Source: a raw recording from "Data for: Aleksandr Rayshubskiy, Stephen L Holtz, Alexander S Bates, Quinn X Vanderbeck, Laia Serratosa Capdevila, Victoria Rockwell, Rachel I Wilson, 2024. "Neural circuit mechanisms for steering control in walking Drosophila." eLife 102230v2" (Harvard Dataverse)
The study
The authors examine neural circuits for steering in walking Drosophila. This part of the deposit holds 177 two-photon trials of the central complex, from four experimental and four control flies.

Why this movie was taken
It is one routine trial of many, from experimental fly 19, and was not chosen for what it shows. Inferred from file labels: GCaMP6f (brighter when calcium rises) in E-PG compass neurons, and the ATP-gated channel P2X2 in P-EN1 neurons, meant to be activated by pump puffs, presumably of ATP; controls lack the P-EN1 driver. The fly is presumably tethered on a ball; walking is not shown. Top: green is channel 1 (inferred GCaMP6f), magenta the red detector (source unknown). Bottom: green dF/F of the same field, black-red-yellow-white for 0 to 2.2, relative to each pixel's 20th percentile. Inferred puffs at 4.7, 14.0, 24.9, 32.0, 42.5 and 53.3 s; dose and site unrecorded. 250 frames, 0.242 s each, 0 to 60.5 s. Each frame averages 3 volumes of 16 planes, so depths overlap. Smoothed, no motion correction: brain movement can change dF/F. Neuropil unnamed (possibly the ellipsoid body, oblique), perhaps extending out of the field; scale and orientation unknown.

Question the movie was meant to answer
Does the calcium signal in the labelled neurons change in strength or position over the trial, and does any change relate to the puffs?

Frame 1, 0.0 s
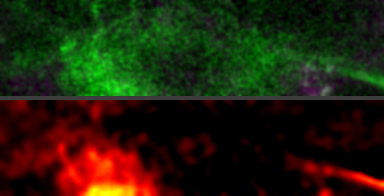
E-PG neurons, the fly's compass cells, normally concentrate their calcium activity in one sector of the ellipsoid body, a ring whose wedges stand for heading directions. Known circuit work shows how this "bump" persists: recurrent excitation sustains it locally while broad inhibition suppresses the rest. P-EN1 neurons carry heading and turning signals; their projections are offset by about one wedge, so when the fly turns, the more active side pushes the bump around the ring. Here ATP should open P2X2, a cation channel flies lack, and depolarize P-EN1 cells, testing whether their drive relocates the E-PG bump and so shifts the internal heading estimate that steering circuits use.

Before the first inferred puff, the compass already appears to hold one heading: GCaMP6f dF/F is high in one flank of the dimly labelled, arch-like neuropil and near baseline across its middle and opposite flank. The active patch runs to the field edge, so its true peak may lie outside. A thin process beyond the quiet flank is also elevated; it is probably a labelled neurite bundle, though tissue movement can brighten such a sharp edge. This activity cannot be puff-evoked within this trial, and one frame cannot show whether it is stable.

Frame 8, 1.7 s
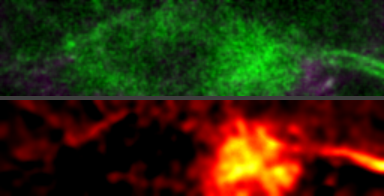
The compass has moved its heading estimate: E-PG activity has left one flank of the neuropil and now fills the opposite flank, about 3 s before the first inferred puff, so P2X2 activation within this trial cannot be the cause. The first flank faded within about half a second, and at 0.7 s GCaMP6f dF/F formed a strong, compact peak on the adjoining part of the lower arc. That peak then weakened and stretched along the arc, and the opposite flank lit up abruptly between 1.5 and 1.7 s. The strong intermediate position suggests a bump travelling around the ring, partly outside the field, though the last step could still be a jump.

Probably the fly turned and its own P-EN1 cells pushed the bump, with ring-wide inhibition silencing the old site; walking is not shown. The visible lower arc makes this look more like a ring than the arch I described. Thin bright outlines and the side process shift, consistent with brain movement that also brings more of the lower arc into view, but the broad exchange between flanks is too large for that.

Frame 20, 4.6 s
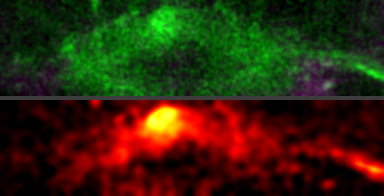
The compass has not settled on a heading. E-PG activity keeps relocating, and these moves start before the first inferred puff at about 4.7 s, so they are the circuit's own dynamics within the trial. GCaMP6f holds on the flank next to the side process until 2.2 s, then collapses there by 2.7 s as a weaker signal appears along the lower arc, reaching toward the opposite flank by 3.2 s. The flank next to the process is strong again at 3.6 s. By 4.1 s activity has left it for the upper arc, where it sharpens into a compact peak at 4.6 s. That last frame lasts about a quarter of a second and overlaps the puff, so only the sharpening, not the move, could owe anything to it.

Activity at upper arc, lower arc and both flanks around a dim centre supports a ring. Probably self-generated turns drive the bump through P-EN1 input, but these steps cannot distinguish back-and-forth swings from full rotations. The weak, spread phases may be a fast bump blurred within a frame or partly outside the field. Such mobility means a shift after a puff will not by itself demonstrate a P2X2 effect.

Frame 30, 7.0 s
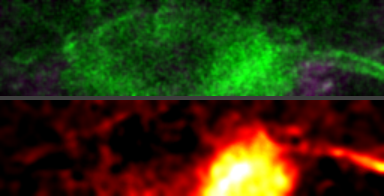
The compass keeps moving its heading estimate across the first inferred puff rather than starting to move because of it. The E-PG bump was already travelling from the flank beside the side process over the upper arc before 4.7 s. By 4.9 s it stretches from the upper arc into the far flank, which it occupies at 5.1 s, then slides toward the lower arc by 5.3 s. These neighbouring steps, about three quarters of a turn from 3.6 to 5.8 s, support travel around the ring. By 5.8 s activity is weaker and split between two places along the lower arc, perhaps because the bump is crossing beyond the field edge. GCaMP6f then recovers on the far flank, peaking at 6.6 s, so a reversal is the simplest reading, though a fast full turn is possible. By 7.0 s that flank has collapsed and the opposite one is strongly active.

P2X2-driven P-EN1 input could have sped this rotation or carried it further, but it did not begin it, and the large 7.0 s shift trails the puff by over 2 s. Self-generated turning explains it equally well. One puff cannot separate these; a repeatable shift after later puffs would be better evidence.

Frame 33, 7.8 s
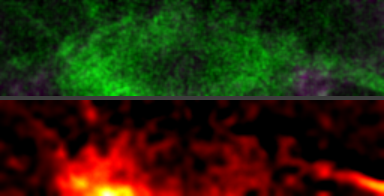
The compass swaps flanks again within about half a second. The E-PG bump holds the flank beside the side process through 7.3 s. By 7.5 s it has dropped sharply, while weaker GCaMP6f dF/F appears along the lower arc and toward the opposite flank, which dominates by 7.8 s, strongest at the field edge. The upper arc stays quiet, so the handover probably runs through the lower arc. However, the peak shifted slightly away from that arc at 7.3 s, and both sites are active at 7.5 s, so a jump also fits. GCaMP6f's slow decay and frame averaging could create that overlap, with inhibition having already silenced the old site.

This resembles the 2.2 to 3.2 s exchange before any puff and comes about 3 s after one, so a self-generated turn remains as plausible as P2X2-driven P-EN1 input. The side process stays elevated while its neighbouring flank empties, so its signal does not simply report that flank's bump; movement may contribute.

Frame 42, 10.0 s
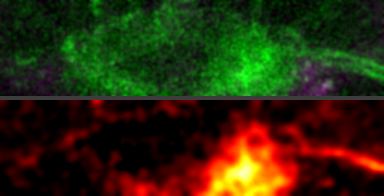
The compass makes an incomplete heading shift, falls back, then completes it. By 8.3 s the E-PG bump has weakened on the flank away from the side process, while the flank beside that process gains activity. Through 8.5 and 8.7 s neither site wins: GCaMP6f dF/F forms two patches, then a weak band along the lower arc with a small peak on the far side. By 9.2 s one compact bump is back on the far flank; by 10.0 s it sits strongly beside the process, leaving only a lower-arc remnant.

The upper arc stays quiet in these frames, favouring back-and-forth swings through the lower arc over full rotations. Ring inhibition normally lets only one bump survive, so the double activity is probably a transition, blurred by slow GCaMP6f decay or partly cropped. These swings come 3.6 to 5.3 s after the first puff and before the second, and resemble the pre-puff exchanges, so they add no clear evidence for a P2X2 effect.

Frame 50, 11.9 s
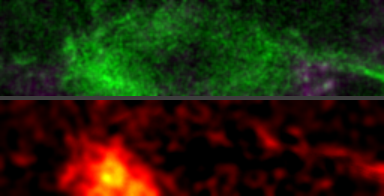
The compass carries its heading estimate from the flank beside the side process back to the far flank, again in stages. E-PG activity there drops sharply from 10.0 to 10.2 s as a weak band spreads along the lower arc, then the flank partly recovers at 10.7 s. By 10.9 s the lower arc's far side has gained GCaMP6f dF/F, and at 11.2 s it holds a compact peak while the old flank fades. After a weak, divided phase at 11.7 s, one bump stands higher on the far flank at 11.9 s. That intermediate peak strengthens the case for travel through the lower arc over a direct jump.

Probably P-EN1 input during a turn moves the bump while inhibition clears the old site, with blur or cropping diluting the transition. Brain movement may add to the 11.7 s dip, since the side process shifts then. This comes about 7 s after the first puff and before the second, so lasting ATP action cannot be excluded, but ongoing heading dynamics are the simpler explanation.

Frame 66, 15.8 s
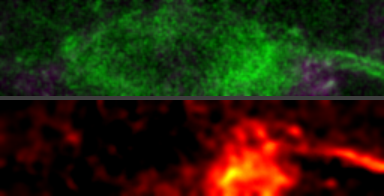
The compass makes its clearest travelling shift so far, and this one brackets the second inferred puff at 14.0 s. Before it, E-PG activity fades on the far flank at 12.6 s, then returns broadly there by 13.1 s and leans toward the upper arc until 13.6 s. That lean reverses around the puff: at 13.8 s the bump spans the far flank down to the lower arc, and by 14.1 s its peak is on that arc's far side. By 14.6 s the flank is nearly silent and GCaMP6f dF/F is strong on the arc's process side, where it stays for about 0.7 s before occupying the flank beside the side process by 15.8 s. These strong intermediate positions support a bump carried through the lower arc rather than a jump.

P2X2-depolarized P-EN1 cells could have pushed it: the delay is about 0.3 s at most, and the rotation sense matches the upper arc-to-far flank-to-lower arc movement after the first puff. Yet the slide may have begun in the frame that ends at the puff, and similar handovers occurred without one, so a self-generated turn remains possible. The side process now shows a second bright strand while the brain is nearly still; the same strand appeared with lower-arc activity at 8.3 s, so it probably belongs to E-PG cells serving that arc.

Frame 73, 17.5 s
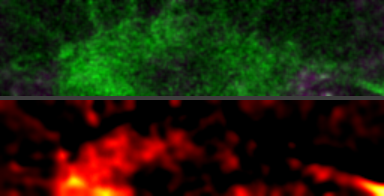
The compass shifts its heading estimate from the flank beside the side process to the far flank, this time with the upper arc taking part. The E-PG bump is strong until 16.0 s, then loses most of its GCaMP6f dF/F within one frame as both flanks become weakly active. By 16.5 s low activity spans the upper arc and far flank, with a small peak at the top of the ring. The first flank partly recovers by 17.0 s, then fades as one bump builds on the far flank at 17.3 to 17.5 s, trailing into the upper arc.

Following the lower-arc passage near 14.6 s, this could complete a full rotation in one sense, but the 17.0 s recovery also allows a reversal. The weak phase is probably a fast bump blurred within frames. At 2 to 3.5 s after the second puff, either P2X2-driven P-EN1 input or self-turning could explain it. The side process shifts from 17.0 s, so its brightening is probably movement; the broad flank exchange is not.

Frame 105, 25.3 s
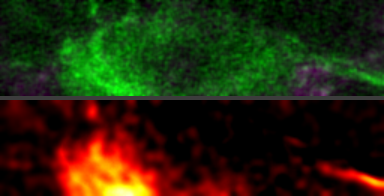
The compass moves its heading estimate off the far flank, holds it on the lower arc, then returns to the far flank before the third inferred puff at 24.9 s. The E-PG bump is strong at 18.7 s on the far flank, reaching toward the upper arc, but by 20.2 s GCaMP6f dF/F has shifted to a broad, two-peaked band along the lower arc. It then narrows to one steady, moderately strong peak on that arc's far side until 21.9 s, and only a faint band remains at 22.6 s. The bump probably lay largely beyond the field edge during the faint phase, although weaker E-PG activity is possible. The far flank is strongly active again by 23.1 s, and the bump creeps toward the upper arc until 25.0 s.

At 25.3 s, within about half a second of the puff, the peak has reversed that creep and slid toward the lower arc. The early direction matches the first two puffs, as expected if P2X2-driven P-EN1 cells push the bump, and this slide starts from a strong, slowly moving bump rather than continuing an earlier one. Yet the 18.7 to 20.2 s shift ran the same way nearly 5 s after a puff, so self-generated turning remains plausible.

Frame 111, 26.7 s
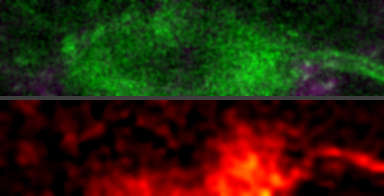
The compass carries its heading estimate through the lower arc to the flank beside the side process, 0.4 to 1.8 s after the third inferred puff. The E-PG bump empties from the far flank by 25.8 s, as GCaMP6f dF/F spreads along the lower arc and its main peak shifts from that arc's far side to its process side by 26.0 s. The advance then falters: by 26.2 s two similar peaks flank a weaker middle, and by 26.5 s the far-side peak is the stronger of a fading pair. One frame later the flank beside the process is active, with a weak lower-arc remnant.

The twin peaks may be one broad bump whose centre lies beyond the field edge, rather than two competing bumps. All three puffs have now been followed early by movement in the same sense, consistent with P2X2-driven P-EN1 input. The hesitation, though, resembles earlier staged swings well away from puffs, and the bump began on the upper arc or far flank each time, so self-generated turning still fits.

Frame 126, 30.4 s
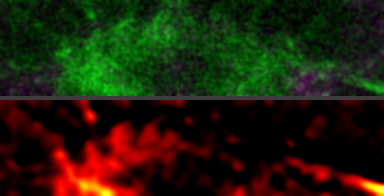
The compass probably completes about one turn of the ring. At 27.2 s E-PG neurons beside the side process form a strong, compact bump, and the lower-arc remnant is gone, as expected when local excitation and broad inhibition leave one winner. That activity fades by 27.9 s, and for one frame at 28.2 s a weak patch appears on the far flank instead. The process-side flank then recovers: GCaMP6f dF/F stretches from it into the upper arc at 28.7 s, peaks between the two at 28.9 s and lies mainly along the arc at 29.2 s. The ring is nearly silent at 29.6 s, and by 30.4 s the far flank is active, with a weaker trail toward the upper arc.

This continues the direction that followed the third puff, so lasting P2X2-driven P-EN1 input could contribute, but self-generated turning could also sustain it. The brief far-flank patch and the silent gap make it less secure than the unbroken passage over the upper arc near the first puff; a reversal through the lower arc is possible. Brain movement at 30.4 s probably exaggerates the thin strands, but not the whole flank's rise.

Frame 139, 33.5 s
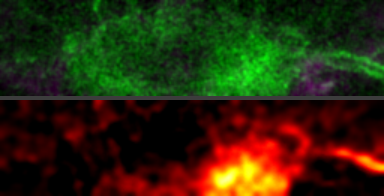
The compass gives its clearest puff-timed response so far: a settled E-PG bump leaves the far flank just after the fourth inferred puff at 32.0 s and crosses the ring. Beforehand, the upper-arc trail withdraws and activity consolidates on the far flank by 31.3 s, which fits arrival from the upper arc. The bump is still there, though weaker, at 32.1 s. By 32.6 s that flank is almost silent and GCaMP6f dF/F spans the lower arc. The peak is on that arc's process side at 32.8 to 33.0 s, where it exceeds the dF/F scale, and on the flank beside the process at 33.5 s.

Four puffs have now been followed early by the same sense of movement, strengthening the case that P2X2-depolarized P-EN1 cells push the bump. The strong peak lies on the same part of the lower arc as after the second and third puffs. Raw GCaMP6f rises there too, so added P-EN1 excitation is possible, though a low resting signal could inflate the ratio. The second strand of the side process brightens again, as it does with lower-arc activity away from puffs, while the brain is nearly still. Similar unprompted shifts keep self-generated turning possible.

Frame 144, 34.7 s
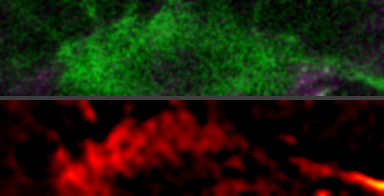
The compass carries its heading estimate on around the ring, completing roughly one full turn within about 2.7 s of the fourth inferred puff. The E-PG bump first lingers beside the side process and tightens into a compact peak at 33.8 s, with the lower-arc trail gone, as expected when local excitation and broad inhibition leave one winner. It fades there from 34.0 s, spreads weakly into the upper arc at 34.3 s, and is strongest on that arc at 34.5 s. By 34.7 s GCaMP6f dF/F runs from the upper arc into the far flank, where the bump sat at the puff.

With no silent gap, this supports rotation better than the turn after the third puff. The weak, wide signal is probably a fast bump blurred by frame averaging and slow GCaMP6f decay. Lasting P2X2-driven P-EN1 input could sustain the rotation, but the pause and renewed movement also fit a self-generated turn.

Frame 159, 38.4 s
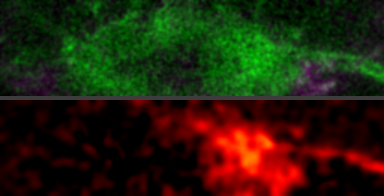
The compass settles for about 2 s after its apparent full turn, then shifts heading again without a new puff. The E-PG bump gathers on the far flank by 35.5 s as the upper-arc trail fades, and is strongest and most compact at 36.4 s, as expected when local excitation and broad inhibition re-form one winner. It is thus back on the flank it held at the fourth puff, which supports the full-turn reading; the stop could mean that P2X2-driven P-EN1 input had waned, or that the fly stopped turning.

By 37.2 s GCaMP6f dF/F has weakened and sits nearer the lower arc, and at 37.4 s the remaining peak lies on that arc's far side. It appears on the arc's process side and the lower part of the flank beside it at 37.7 s. Weak activity covers that flank and part of the upper arc at 37.9 s, becoming a strong bump on the flank by 38.4 s. The route is therefore probably through the lower arc, in the same sense as after the puffs, although the signal is weak while it crosses. Starting about 5 s after the puff, this shift is probably self-generated, though lingering ATP cannot be excluded.

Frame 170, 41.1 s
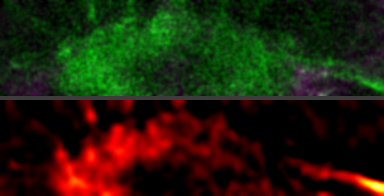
The compass carries its heading estimate over the top of the ring without a new puff. The E-PG bump weakens beside the side process at 38.9 s, when a separate small peak appears on the upper arc. By 39.4 s activity again concentrates on that flank's upper part, then slides onto the upper arc by 39.8 s and strengthens there at 40.1 s. After a weak, spread phase at 40.6 s, the far flank dominates at 41.1 s, trailing into the upper arc. This strong intermediate position supports travel rather than a jump.

Because the preceding shift probably ran through the lower arc, the bump has made about one full turn in the same sense as after the puffs, in just under 5 s. It comes 4 to 9 s after the fourth puff and before the fifth, so self-generated turning is the likelier drive, and direction alone becomes weaker evidence for P2X2. The process's bright outer end at 40.6 to 41.1 s is probably brain movement.

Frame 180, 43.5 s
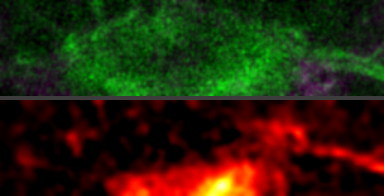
The compass repeats its response to the fourth puff almost step for step: a settled E-PG bump leaves the far flank just after the fifth inferred puff at 42.5 s. Beforehand, the upper-arc trail withdraws and the bump tightens on that flank by 42.3 s, as local excitation and inhibition would produce. It is weaker but still there at 42.8 s. By 43.0 s the flank is nearly quiet and GCaMP6f dF/F spans the lower arc, and by 43.5 s a strong peak sits on that arc's process side.

Five puffs have now been followed early by the same sense of movement, and the last two share a similar delay of about half a second. This timing, more than the direction, favours P2X2-driven P-EN1 input. So does the destination, since the peak again reaches the part of the lower arc it occupied after the second to fourth puffs. The second strand of the side process brightens again with lower-arc activity, while the brain is nearly still. A brief brain shift occurs in the puff frame itself, as it did just after the third and fourth puffs, so the puff may nudge the tissue or the fly may move. A startled turn would also be puff-timed; comparison with controls lacking the P-EN1 driver is needed.

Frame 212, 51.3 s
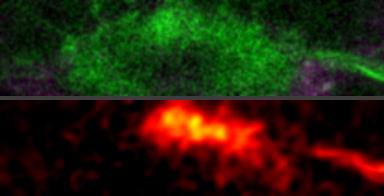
The compass completes another full turn after the fifth puff, more slowly than after the fourth. At 44.7 s, about 2.2 s after the puff, E-PG neurons beside the side process form one compact bump near the top of the dF/F scale. Raw GCaMP6f brightens in the same place, so calcium has probably risen, not just the ratio, and extra P-EN1 excitation could contribute. The bump then slides onto the upper arc by 45.2 s, spreads from there into the far flank at 46.2 s and lies on the far flank at 46.7 s. It has thus regained its pre-puff position in about 4 s, through every visible part of the ring.

It weakens along the way and is among the faintest signals of the trial so far at 47.4 to 47.6 s. In other work E-PG bump amplitude rises with turning speed (PMC5440168), so the fly may have stopped turning; blur from fast movement is less likely for a signal this still.

Activity reappears low on the process-side flank at 47.9 s by an unresolved route, with some brain movement in that frame. It then climbs slowly onto the upper arc and strengthens by 51.3 s. Some 5 to 9 s after the puff, this drift is more likely self-generated.

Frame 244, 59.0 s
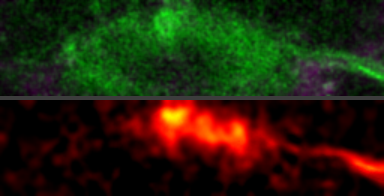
The sixth inferred puff, at 53.3 s, precedes the strongest E-PG response noted so far, and this time the compass seems to jump. Before the puff the bump sits at the top of the ring and leans increasingly toward the far flank from 52.5 to 53.5 s. At 53.7 s a new patch appears on the lower arc's process side while the old upper-arc site still glows, joined by weak activity through the process-side flank; the far flank and the arc's far side are quiet. By 53.9 s the upper arc has nearly emptied and the new site exceeds the dF/F scale. Raw GCaMP6f reaches its highest level of the trial so far at 54.4 s, supporting a real calcium rise. P2X2-depolarized P-EN1 cells could supply that excitation, with ring inhibition silencing the old bump.

Activity reached or approached the lower arc within about a second of every puff, this time despite starting on the upper arc and without passing over the far flank. Local P-EN1 stimulation may therefore impose a preferred location, rather than only push the bump one way as I emphasized.

The bump then climbs the process-side flank and is back on the upper arc by 55.4 s, where it stays until 59.0 s. It has regained roughly its pre-puff place in about 2 s; a corrective turn toward a heading goal is possible, but walking is not shown.

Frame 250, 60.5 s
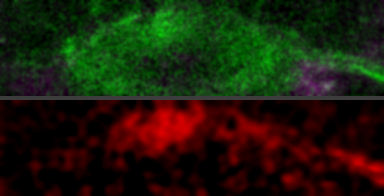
The compass wavers around the top of the ring, then its E-PG activity fades without clearly reappearing elsewhere in view. At 59.0 s the bump spans the upper arc toward the side process. Its main peak is nearer that flank at 59.3 s, then back at the top and leaning toward the far flank by 59.8 s. Small opposing turns, relayed by P-EN1 cells, could cause this. From 60.0 to 60.5 s, GCaMP6f dF/F falls almost in place. Unlike the flank handovers, no strong new peak appears, so reduced drive is plausible, perhaps because the fly slowed. The fade could also be the blurred start of a fast shift, or the bump leaving the field.

This comes 5.7 to 7.2 s after the sixth puff, so it is probably ongoing heading dynamics. Across the trial, the bump changed strength and position with and without puffs. The repeated early movement to or toward the lower arc supports a P2X2 effect, but only comparison with controls and walking can separate it from puff-triggered turning.

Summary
E-PG compass neurons represent heading as one bump of calcium activity around a ring. In other work, local excitation sustains the bump, broad inhibition suppresses competitors, and P-EN1 cells move it during turns (PMC5440168). Here GCaMP6f dF/F usually forms one main patch, on either flank, the lower arc or the upper arc of a probable ring.

The bump was mobile before any inferred puff, crossing from the far flank to the flank beside the side process by 1.7 s. It then made about three quarters of a turn from 3.6 to 5.8 s, a rotation already under way at the first puff. Staged flank exchanges continued to 11.9 s. Near the second puff it travelled through the lower arc (13.8 to 15.8 s). It probably circled the ring from 25.0 to 30.4 s and did so more clearly from 32.1 to 34.7 s and from 42.5 to 46.7 s. A further turn (36.4 to 41.1 s) had no new puff. After the sixth puff the bump appeared to jump to the lower arc (53.7 to 53.9 s), with the strongest calcium rise of the trial. It then returned to the upper arc by 55.4 s and weakened there by 60.5 s. Self-generated turning and P2X2-driven P-EN1 input probably both contributed.

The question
Yes for strength and position: compare the far flank at 0.0 s, the process-side flank at 10.0 s and the weak upper arc at 60.5 s. The relation to puffs is well supported, but not proven by this movie. From about 0.5 to 1.7 s after the puffs, activity clusters on or near the lower arc more tightly than expected for puffs at random times (about 1 chance in 100), and its peak also rises. A second experimental fly (fly 17) put a strong bump on much the same part of its ring after all four puffs. Two trials of one control fly lacking the P-EN1 driver (17 puffs) showed no consistent relocation, though their bumps were weak and often out of view. This favours P2X2 activation over a startled turn. However, large shifts before 4.7 s and at 36.4 to 41.1 s show that puffs are not required, and in a puff-free trial of this fly activity often sat near the same site. Walking data, confirmed puff times and the whole ring are missing.

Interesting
First, the bump regained roughly its pre-puff position 2 to 5 s after puffs two to six: the far flank after puffs two to five, the upper arc after the sixth. This could reflect a preferred heading to which the fly steers back. After the fourth and fifth puffs, however, it went on around the ring rather than back the shorter way, so a sustained turn also fits. Confidence is low to moderate. Test it with walking data and occupancy across trials, including trials without puffs.

Second, handovers often passed through weak or two-peaked activity, and some fell back before completing (8.3 to 10.0 s). This could mean that P-EN1 drive must overcome a bump held in place by recurrent excitation. Confidence in the pattern is moderate, in the mechanism low, because blur, slow GCaMP6f decay and cropping could produce it. Test with faster, whole-ring imaging of E-PG and P-EN1 cells.

Third, P-EN1 stimulation may excite particular wedges, imposing a location rather than only a direction. The lower arc's process side became strongly active after puffs two to six, and at 53.7 s a new patch lit there while the old upper-arc site was still active. Confidence is moderate, helped by the similar result in fly 17. Test by varying the puff site and the bump's starting position, with more controls lacking the P-EN1 driver.

